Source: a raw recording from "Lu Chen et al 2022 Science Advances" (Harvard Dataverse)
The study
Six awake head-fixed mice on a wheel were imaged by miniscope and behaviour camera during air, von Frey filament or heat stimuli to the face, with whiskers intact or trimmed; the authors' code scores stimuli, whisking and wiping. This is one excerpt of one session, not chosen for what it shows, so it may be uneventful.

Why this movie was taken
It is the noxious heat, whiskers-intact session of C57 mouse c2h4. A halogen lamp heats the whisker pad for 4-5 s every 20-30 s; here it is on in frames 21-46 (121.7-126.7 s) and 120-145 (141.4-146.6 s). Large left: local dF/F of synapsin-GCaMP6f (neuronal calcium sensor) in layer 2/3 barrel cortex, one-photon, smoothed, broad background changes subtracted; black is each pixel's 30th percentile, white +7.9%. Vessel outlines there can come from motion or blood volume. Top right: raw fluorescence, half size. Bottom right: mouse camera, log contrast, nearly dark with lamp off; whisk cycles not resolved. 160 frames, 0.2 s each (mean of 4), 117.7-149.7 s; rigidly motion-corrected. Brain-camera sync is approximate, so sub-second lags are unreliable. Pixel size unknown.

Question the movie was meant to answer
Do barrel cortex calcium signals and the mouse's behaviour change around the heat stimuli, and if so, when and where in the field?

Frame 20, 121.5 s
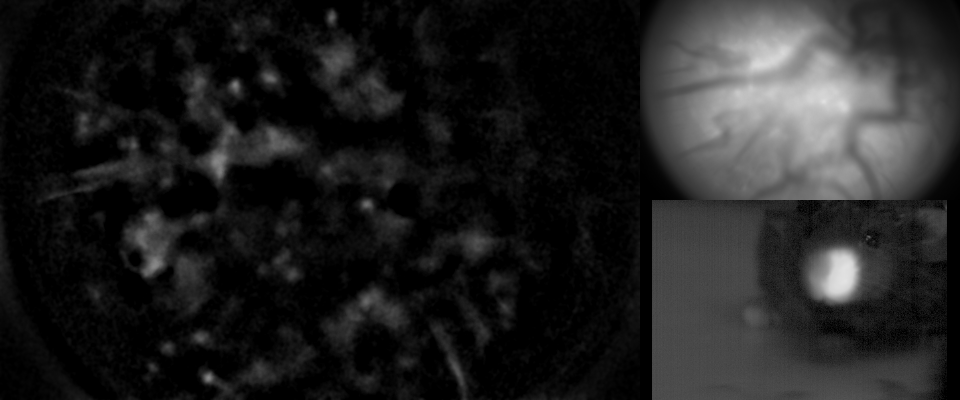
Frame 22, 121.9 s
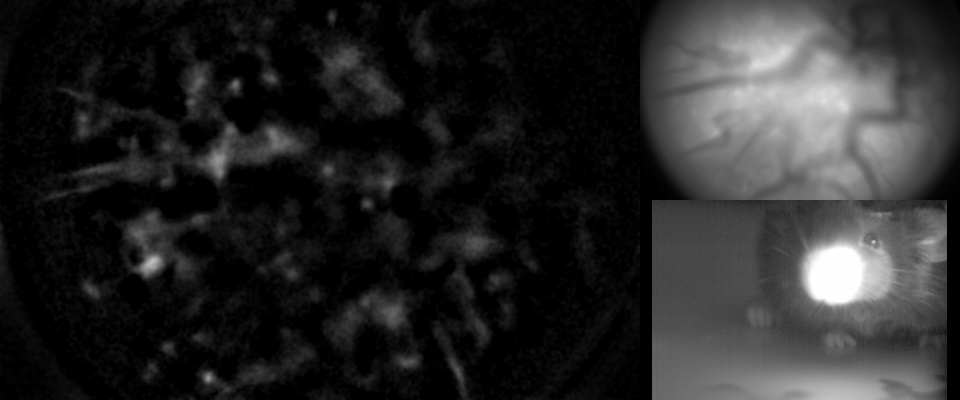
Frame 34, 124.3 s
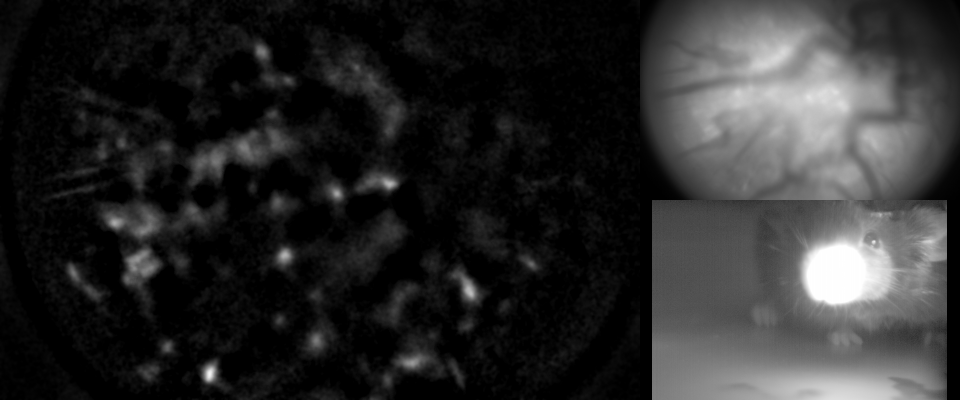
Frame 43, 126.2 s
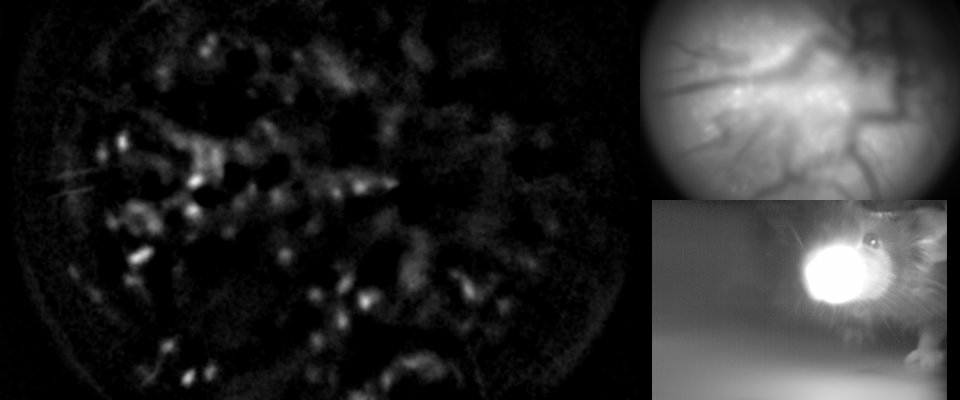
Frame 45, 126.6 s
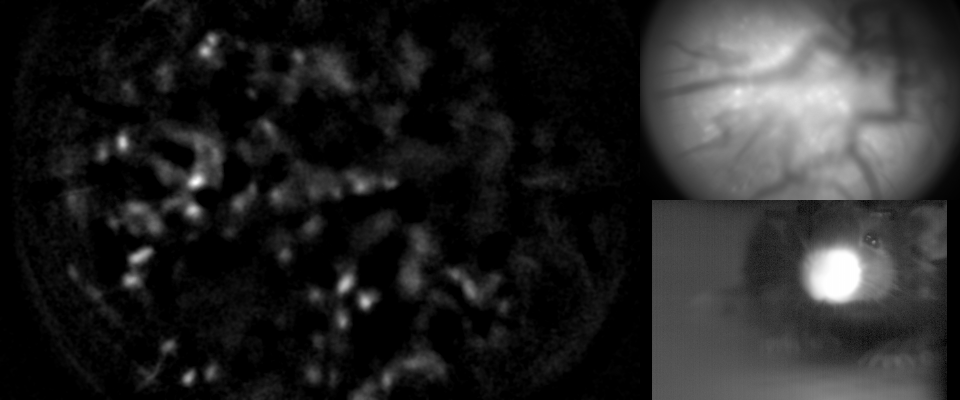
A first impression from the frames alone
The same left-edge area rises about 1.8 s before the lamp in both trials. Seen: a patch in this area is rising by about 119.9 s, with the lamp at 121.5-121.7 s. A spreading, much stronger cluster is there by 139.6 s, with the lamp at 141.4 s. The leads are similar and the areas overlap, although the exact members differ. Before the second lamp no paw, snout or whisker shift was detected and whole-field fluorescence was falling. Established: quiet-state fluctuations and expectation can both change layer 2/3 firing. Inference: a cue such as experimenter or lamp handling, learned timing (these onsets are about 20 s apart), undetected whisking or chance. A constant brain-camera offset of nearly 2 s would also turn a heat response into a pre-lamp rise, so sync must be checked first.

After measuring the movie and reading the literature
Pre-lamp rises look like ordinary ongoing cortical flicker
Part of a mouse's whisker cortex did brighten about two seconds before each of two heat pulses, but mostly different spots brightened each time, and pairs of brightenings this alike were common at other moments, so these two pulses give no evidence that the brain anticipated the heat.

Tests that could not be run come first: this excerpt has two lamp onsets, with no random or omitted heats and no whisker tracking, and camera-brain sync is not verified. Expectation can therefore be called unsupported here, not disproved.

Does a patch of barrel cortex become active before the heat? Brightening is there in 2 of 2 pre-lamp periods. A soft patch starts at frames 10-12, before the lamp at frame 20, and a brighter cluster jumps at frames 108-111, before the lamp at 119. Raw fluorescence rises locally by about 9-12% while a far region stays flat or falls, and the field moves no more than 0.1 raw pixel. Filtering, the percentile baseline and motion therefore did not create the rises. Excerpting two trials and choosing the area afterwards could create the apparent repeat.

The repeat is weak. The footprints overlap little (Dice 0.16, r -0.07), and the pixels they share jump 0.6 s before one lamp and 2.2 s before the other, after steps at frames 91 and 95. The trial 1 mask changes by 50 then 8 grey levels, the trial 2 mask by -1 then 43.

Chance suffices. When masks are drawn by the same rule from 435 arbitrary time pairs in the same box, 19-38% match the observed values; with any box allowed, 44-86% do. A field-wide search for an area rising before both lamps gives p 0.30 here and chance in 6 of 6 movies. Pre-lamp events number 19 and 12 against a median of 18.

Against this reading: each rise is large alone (98th and 95th percentile), and masks fitted to both events gave p 0.006-0.017, which is circular. Pre-lamp maps were unusually similar in two other movies, including this mouse's trimmed session, and one of 18 box tests there was low (p 0.024). Those shared rises are mostly central, and the masks from this movie fall before that session's first lamp.

A two-second sync error is unlikely, not excluded: the lag it needs correlates at -0.15 to 0.16 in 6 of 6 movies, but best lags scatter from 0 to 12 frames and a rim test disagreed. A paw change follows the trial 1 onset; whisking is unresolved.

Cause and cellular origin are untested; ongoing awake activity is an inference, consistent with PMC8632658. The nearest opened paper, PMC2531182, found cue responses growing in cingulate but not S1 in rats, while noting human S1 anticipation. The source article was not found; the record is silent. Nothing new remains.

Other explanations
(1) Expectation, learned timing or a lamp-handling cue (about 4%). For: similar nominal lead, lamps 20 s apart, similar pre-lamp maps in 2 of 6 movies. Against: no shared footprint, no event excess, not better than arbitrary times here. Omitted or randomly timed lamps do not exist in these excerpts. (2) Sync offset of about 2 s turning a heat response into a pre-lamp rise (about 4%). This needs the brain record to run about 9 frames ahead. Between heats, correlation of motion change with brightness change at that lag is -0.15 here and -0.15 to 0.16 in 6 of 6 movies; best lags are 0 to +12. At running stop here, camera motion drops at about frames 93-96 and raw fluorescence at 92-95. Weak and inconsistent: this movie's best lag is +8 (r 0.54) with 0.13 at zero, and the rim test gave no consistent lag, including -8 (r 0.24) here. Sync is not verified. (3) Undetected whisking or a small limb movement (about 5%). Paw-box change is 3.1 at about frame 14, after the trial 1 rise begins; earlier 2.5-2.9 values at frames 5-8 partly coincide with lighting flicker. In trial 2 the paws and snout stay near flicker level. Whisking is not resolved. (4) Motion, focus, vessels or background subtraction (about 2%). Against: shifts <=0.1 pixel, raw local rises of about 9-12% with a flat or falling far region. Blood volume is not measured.

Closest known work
Nearest opened: PMC2531182, rats, tone paired with noxious laser: responses to the cue grew significantly in anterior cingulate but not S1; laser responses grew in all areas. Same: S1 before a predictable noxious heat. Differs: explicit tone, single units, rats, intervals of at least 60 s. Its discussion says human imaging has reported anticipatory S1 activation, which speaks the other way. PMC9243138 (opened): mouse S1, noxious heat to the whisker pad; few barrel-field layer 2/3 neurons respond, dysgranular zone does. Evoked responses only. PMC8632658 (opened): mouse barrel cortex imaging with LFP; spontaneous activity before stimuli seems much higher when awake. No heat. PMC10860602 and PMC6565743 (abstracts only): movement or running with whisking changes barrel cortex activity. Left as new: nothing, since the pre-lamp repeat did not hold.

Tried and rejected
Tile event counts: no pre-lamp excess here. Regional 'any rise' test: too permissive, the left-edge box rose in every window. Union and overlap masks (p 0.006, 0.017): circular, replaced by the selection-matched null. Lead shifts of -4 to +2 frames in that test changed the union value only from 19.6 to 25.9, rising after rather than before the lamp time. Rim-shift sync and derivative sync: inconsistent lags, so sync stays unverified. High map similarity in c2h2 full and c2h4 trimmed: in c2h2 the maps share falling left-centre patches and a rim change (by eye); in c2h4 trimmed, 5 shared rising tiles against 1.4 expected (null fraction 0.096), mostly central, one near this area's edge. Not explained further.

